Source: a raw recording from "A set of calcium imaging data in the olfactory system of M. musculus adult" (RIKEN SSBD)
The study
The collection uses in vivo two-photon GCaMP imaging in adult mice, from sensory neuron cell bodies in the nose to their axon terminals and to mitral/tufted cells in the olfactory bulb, to compare activity during nasal airflow and during odors.

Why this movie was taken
It is one trial of a series on mechanosensory (airflow) responses, not chosen for what it shows. It films olfactory sensory neuron cell bodies in the epithelium; the site and the use of an unnamed odor are inferred from a folder name. GCaMP (variant not recorded) brightens when calcium rises. Artificial sniffing is inferred at one cycle per 0.6 s. Stimulus times are not recorded; odor onset is only inferred, at about 49 s. Both panels show the same 509 x 24 µm strip. Top: fluorescence in gray. Bottom: dF/F against the mean of 42-47 s, blurred by 3 µm: black no change, red to yellow to white increase, blue to cyan decrease. There are 282 frames, 0.106 s apart, each the mean of 3 scans, from 30.0 to 59.8 s of a 60 s recording. Motion and bleaching are uncorrected; airflow may move the tissue.

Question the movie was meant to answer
Does calcium in these neurons change during artificial sniffing and the probable odor period, and if so, in which cells and when?

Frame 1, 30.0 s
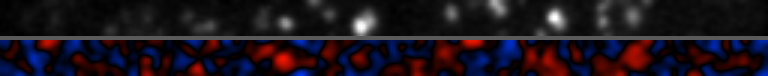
Olfactory sensory neurons are bipolar cells: a dendrite ends in cilia in the nasal mucus, and an axon runs to the olfactory bulb. The strip probably cuts through their cell bodies in the epithelium. From other work, each mature neuron typically expresses one odorant receptor. An odor binding it activates Golf and adenylyl cyclase III, and cAMP opens CNG channels that admit calcium. A calcium-activated chloride current then helps depolarize the cell, and firing opens voltage-gated calcium channels in the soma, where GCaMP reports the rise. Some of these neurons also respond to airflow pressure, apparently through the same cAMP cascade. The trial therefore asks which cells follow the sniffing and which are recruited by the probable odor near 49 s.

For now the population shows no clear coordinated response. About a dozen somata stand out, a few much brighter than their neighbours, which could reflect more GCaMP, higher resting calcium or better focus. The dF/F map is a mosaic of weak rises and falls that mostly ignores cell outlines, as expected from noise in dim tissue. One soma left of the brightest pair, and an area around the right-hand group, sit modestly above their 42-47 s level; spontaneous activity, later bleaching or tissue movement could each explain that.

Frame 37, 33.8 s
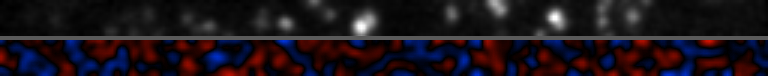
The olfactory sensory neurons stay near resting calcium over these 3.8 s, with no soma showing a clear rise and decay. What does recur is a brightness ripple once per inferred sniff, about every 0.6 s: roughly 4% either way in the brightest pair and about twice that in the dim soma just left of it. Most somata crest together, the nearly cell-free right end brightens in step, and the strip shifts by about 0.1 µm each cycle. Airflow moving the tissue through focus, or changing the collected light, is therefore likelier than many neurons pulsing calcium in unison.

The brighter soma left of the pair and one in the right-hand group average a few percent above their 42-47 s level, while the brightest pair does not. General bleaching explains that poorly; a slow shift in position or slightly higher resting calcium in those two cells could.

This does not rule out airflow responses. Calcium pulses in time with the movement would be hidden in the ripple, and GCaMP's slow decay would probably shrink them. What is absent is a large, sustained build-up in any cell.

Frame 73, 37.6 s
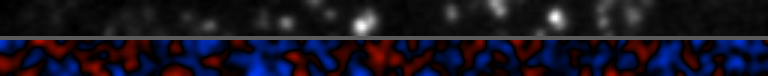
The olfactory sensory neurons remain near resting calcium, and no soma shows a rise that persists and then decays. The sniff-rate ripple continues: the brightest cells and the dim tissue between them fall and recover together about every 0.6 s. The dip at 35.1 s, when the brightest pair and much of the right-hand group drop about 10% below their 42-47 s level, is one of the deeper troughs of this rhythm and is gone by 35.4 s. Because dim tissue falls too, airflow shifting the tissue out of focus, or changing the detected light, is more likely than many neurons lowering calcium together.

The brighter soma left of the pair and the one in the right-hand group now average within a few percent of baseline and swing to both sides of it, which argues against sustained spontaneous firing there. If airflow is driving these cells, any calcium response is too small to separate from the shared ripple here.

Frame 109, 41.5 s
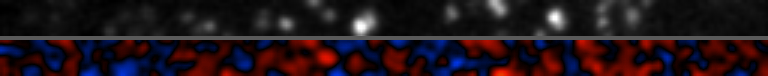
The olfactory sensory neurons still show no clear calcium response; the strip only brightens and dims with each inferred sniff. It lies below its 42-47 s level in troughs such as 38.3 and 39.4 s and above it in crests such as 38.5, 40.2 and 41.5 s. Averaged over whole cycles, the brightest pair stays within about 1% of baseline and dim tissue ends only 2-3% higher. Many neurons gaining calcium together should brighten somata most, yet the change is as strong in dim tissue between somata and at the nearly cell-free right end, so airflow-driven focus movement or a change in collected light fits better. Weak out-of-focus activity cannot be excluded.

The dim soma just left of the brightest pair has one of the largest swings, about 8% either way, and stands out at the crests near 40.2 and 41.5 s. It crests with its neighbors and its average does not build up, so movement through focus is the simplest reading. A small airflow-driven calcium pulse in that cell would look similar and remains possible.

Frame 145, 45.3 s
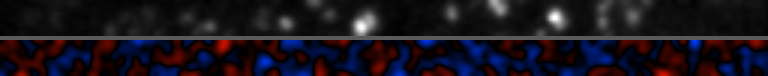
The olfactory sensory neurons are still near resting calcium. Weak increases and decreases keep alternating across the strip at the sniff rate, including between somata, so the pattern again suggests airflow-driven movement or light changes. Most of this stretch also lies inside the 42-47 s reference, so values average close to zero by construction; it mainly shows the flicker an odor response must exceed.

The dim soma just left of the brightest pair is raised at 41.5, 42.1 and 44.6 s and weak at 42.7 s. The swing recurs every sniff, about 8% either way and nearly in phase with the brightest pair, so it is not random noise. It is not a distinct event either, because the cell's average stays at baseline. Movement through focus, including light from the soma just above it, probably accounts for most of it. A small calcium pulse on each airflow cycle cannot be separated from that, since movement and airflow share the same timing.

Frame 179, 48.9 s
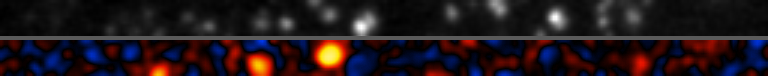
A small subset of olfactory sensory neurons now raises calcium sharply, the first clear response in the trial. The neurons show only sniff-rate flicker until about 48.3 s. The dim soma just left of the brightest pair then starts first, at about 48.4 s, and climbs to a strong rise by 48.7 s. Two dim somata farther left follow about 0.3-0.4 s later, rising from about 48.8 s. Each rise is compact and also brightens the soma in raw fluorescence, while the brightest pair and most other cells stay near baseline. A shared focus or light change would not pick out cells this way.

The timing fits the probable odor, although its onset is itself inferred. Most likely these cells carry receptors that bind it, so cAMP-driven depolarization and firing open somatic calcium channels. The order and the different amplitudes could reflect receptor sensitivity, odor access or GCaMP level. A changed airflow remains possible, but sniffing alone produced nothing comparable earlier. A faint rise in the right-hand group at 48.9 s is still within flicker.

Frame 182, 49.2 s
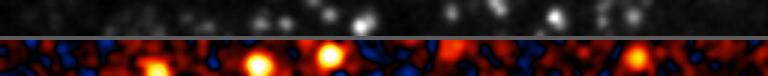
The odor-timed response is strengthening and gaining neurons. Over about 0.3 s, the soma just left of the brightest pair changes little until 49.1 s and then jumps; that step comes as the whole strip passes from a sniff trough to a crest, so movement exaggerates it. The next responder to its left climbs steadily to match it, and the leftmost also grows. A dim soma at the far side of the right-hand group builds from about 49.0 s to a compact rise that also shows in raw fluorescence.

The staggered onsets, spread over roughly 0.7 s, probably reflect differences in receptor sensitivity or local odor access. In other work, sensory-neuron terminals in the bulb began responding about 0.2-0.3 s after an odor inhalation (PMC6597857), so the later cells here may have needed a second sniff. Somatic calcium and GCaMP then lag and sum the firing. Half an inferred sniff cycle is too short to show sniff locking.

A soma between the brightest pair and the right-hand group joins weakly from about 49.1 s. Dim tissue across the strip also brightens at 49.2 s as the sniff crests, but by much less than this soma. The brightest pair stays near baseline, so recruitment remains selective.

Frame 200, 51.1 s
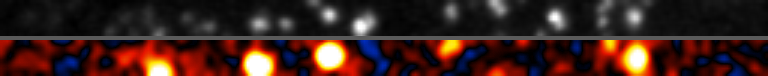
The odor-timed response is growing into a sustained calcium elevation, and recruitment is still widening. All four earlier responders keep climbing. The two on the left approach their ceiling by about 50.5-51 s, whereas the soma left of the brightest pair, although first to start, is still rising at 51.1 s, as is the far-right responder. The soma between the brightest pair and the right-hand group levels off by about 50 s. Two slower cells join: a dim soma beside the far-right responder climbs gradually from about 49.3 s, and another, left of the leftmost responder, rises weakly from about 49.5 s. The brightest pair stays near baseline.

Continued odor probably keeps CNG channels open and the cells firing, so calcium entry exceeds clearance, and slow GCaMP decay helps successive sniffs sum. Later cells may have lower receptor affinity or receive odor more slowly.

Dim tissue still swings at the sniff rate. Because this is not confined to somata, airflow-driven movement is likelier than sniff-locked calcium; it also contributes to the responders' brief dip at 49.5 s. Beneath the swing, dim tissue gains roughly 10% while bright nonresponders do not, probably from responding cells out of focus.

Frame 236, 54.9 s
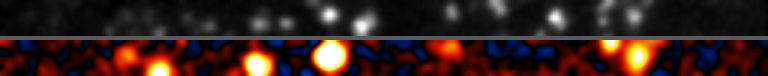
The responding olfactory sensory neurons now diverge: some are still gaining calcium while others slowly lose it. The soma left of the brightest pair keeps climbing to about 54 s and then levels off, a gain the saturated dF/F display hides. The cell beside the far-right responder climbs to about 53.6 s and then holds, and the dim soma left of the leftmost responder rises to about 53 s and stays there, making it a seventh responder. The next two responders to the left and the far-right cell peak at about 51-52 s and then decline. The nearer of those left cells loses most, about 30% of its peak by 54.9 s. The soma between the brightest pair and the right-hand group declines modestly. The brightest pair still does not join.

The declines probably reflect adaptation: in other work, calcium entering through CNG channels feeds back to reduce their current (PMC9960254), and calmodulin mediates part of this (PMC12549891). Cells still gaining calcium until about 54 s suggest that odor was still present then, although lingering odor or cAMP after an earlier offset cannot be excluded. Bleaching or focus drift may add to the declines, but cannot easily explain neighboring cells moving in opposite directions.

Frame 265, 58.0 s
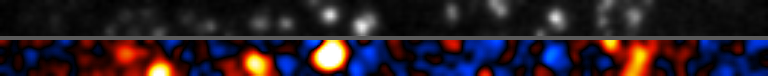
The responding olfactory sensory neurons remain elevated about 9 s after the probable odor onset, with a slow, unequal decline. The soma left of the brightest pair stays strongest and loses only a few percent. The next responder to its left declines steadily to roughly half its peak, and the leftmost and far-right cells to about two thirds. The soma between the brightest pair and the right-hand group settles at a bit over half its peak. The seventh responder, left of the leftmost one, does not decline, and the late cell beside the far-right responder holds until about 57 s.

Plateaus lasting this long in some cells while others fall fit adaptation under continuing odor somewhat better than calcium clearance after odor removal, which should lower them all; unequal lingering of odor or cAMP keeps the second reading open.

The brightest pair, a bright nonresponder in the right-hand group and dim tissue dip together at 56.0, 57.5 and, most deeply, 58.0 s, in time with the inferred sniff. This suggests focus movement rather than odor inhibition of those neurons, and it exaggerates the responders' dimming at those moments.

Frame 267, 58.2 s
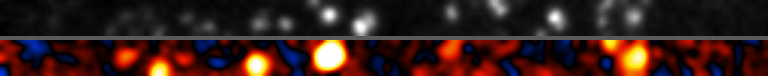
The olfactory sensory neurons keep their odor-timed calcium elevation, and the deep dip at 58.0 s is brief. By 58.1 s the brightest pair, the bright nonresponder in the right-hand group and the dim tissue between somata are back near baseline, and weak increases predominate by 58.2 s. A shared reversal within about 0.1 s, including outside cell bodies and in time with the sniff, fits tissue moving back into focus better than many neurons regaining calcium together. The far-right responder also changes from a streak to a compact, soma-shaped signal, as expected if movement had distorted it.

The soma between the brightest pair and the right-hand group reads low in the dip but is clearly raised again by 58.2 s, so it has not returned to baseline. The soma left of the brightest pair remains the strongest, and the late cell beside the far-right responder and the seventh responder remain elevated. The leftmost responder looks slightly weaker at 58.2 s, within the scatter around its slow decline. The interval is too short to separate adaptation from clearance after odor removal.

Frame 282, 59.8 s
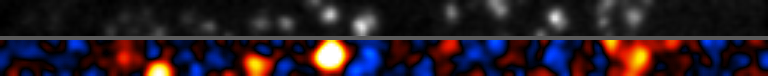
The responding olfactory sensory neurons still hold raised calcium when the filmed record ends, about 11 s after the probable odor onset. The soma left of the brightest pair remains strongest, roughly 10% below its peak. The leftmost responder continues its slow decline to about 60% of peak, and the next one in from it has fallen to about 40%. The late cell beside the far-right responder has begun to decline, while the seventh responder holds steady. The soma between the brightest pair and the right-hand group keeps about half its peak rise.

The brightest pair sits slightly below reference from 58.7 s, mainly its dimmer member, while other tissue is mixed. Focus drift, bleaching or a small drop in resting calcium could explain this; odor inhibition is possible but unproven. At 59.8 s a deep dip also takes in the bright right-hand nonresponder and dim tissue, like the one at 58.0 s, so movement probably exaggerates the responders' final dimming.

Overall, this trial shows selective, odor-timed recruitment. A sniff-rate ripple runs throughout, but cell-free tissue shares it, so no sniff-locked calcium can be separated from movement. Without a complete return to baseline or a recorded odor offset, adaptation and clearance cannot be fully separated.

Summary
Olfactory sensory neurons convert odor binding into cAMP, open CNG channels and depolarize. Firing then admits calcium through voltage-gated channels in the soma, where GCaMP reports it; that cascade comes from other work. From 30.0 to about 48.3 s, the neurons showed no sustained rise, only noise and a ripple of a few percent at the sniff rate (every 0.6 s). Most cells and cell-free tissue shared the ripple, with a lateral shift of about 0.1 µm, so it is mostly movement or light change. At about 48.4 s, close to the inferred odor onset, the dim soma left of the brightest pair rose sharply; two somata farther left followed at about 48.8 s, a far-right cell at 49.0 s and a weaker central cell at 49.1 s. Two slower cells, one beside the far-right cell and one left of the leftmost responder, climbed from about 49.3-49.5 s until about 53-54 s. The brightest pair did not join. Responses then diverged: the strongest, although first to start, climbed until about 54 s and lost only about 10% by the end, while the next cell to its left fell to about 40% of its peak. Calcium was still raised in all seven near the end, so full recovery was not filmed.

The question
The movie answers partly. For the probable odor period the answer is yes: calcium rises in seven somata, two of them weakly, starting at about 48.4 s and lasting to the end. The 49.2 and 54.9 s frames show this best, against 30.0 and 41.5 s; raw brightening supports real calcium signals. Two other trials of the same strip show the same leading cell and the same main responders at the same times. Attribution to odor rests on an inferred onset, and an airflow change remains possible.

For sniffing, fluorescence does change at the sniff rate throughout, but cell-free tissue changes too, so the movie cannot show that calcium does. No cell has a sustained response before about 48.3 s. Small airflow responses cannot be excluded, because movement, noise, GCaMP's slow decay and missing stimulus times could hide them.

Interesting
1. The clear responders include somata that were dim at rest, while the brightest pair stayed silent. The bright cells may carry receptors that do not bind this odor, or have high resting calcium or saturated GCaMP. Silence is well supported; its cause is not. An odor panel, forskolin to raise cAMP, and a co-expressed calcium-insensitive fluorophore would separate these.

2. The strongest responder also had one of the largest sniff-rate ripples, about 8% either way before the odor, and in proportion to its brightness this roughly halved during the response. Two other trials show the same. It might sense airflow through the same cascade, but an adjacent soma that ripples just as much could leak light into it. I have low confidence in a calcium origin. Trials with and without flow, recorded airflow, a calcium-insensitive fluorophore, and adenylyl cyclase III or CNG channel loss would test it.

3. Neighboring far-right cells diverged: one climbed late while the other declined. Receptor affinity, odor access or adaptation may differ. I am confident of the divergence, not its cause. Varying concentration and recording odor onset and offset, with motion correction, would help.

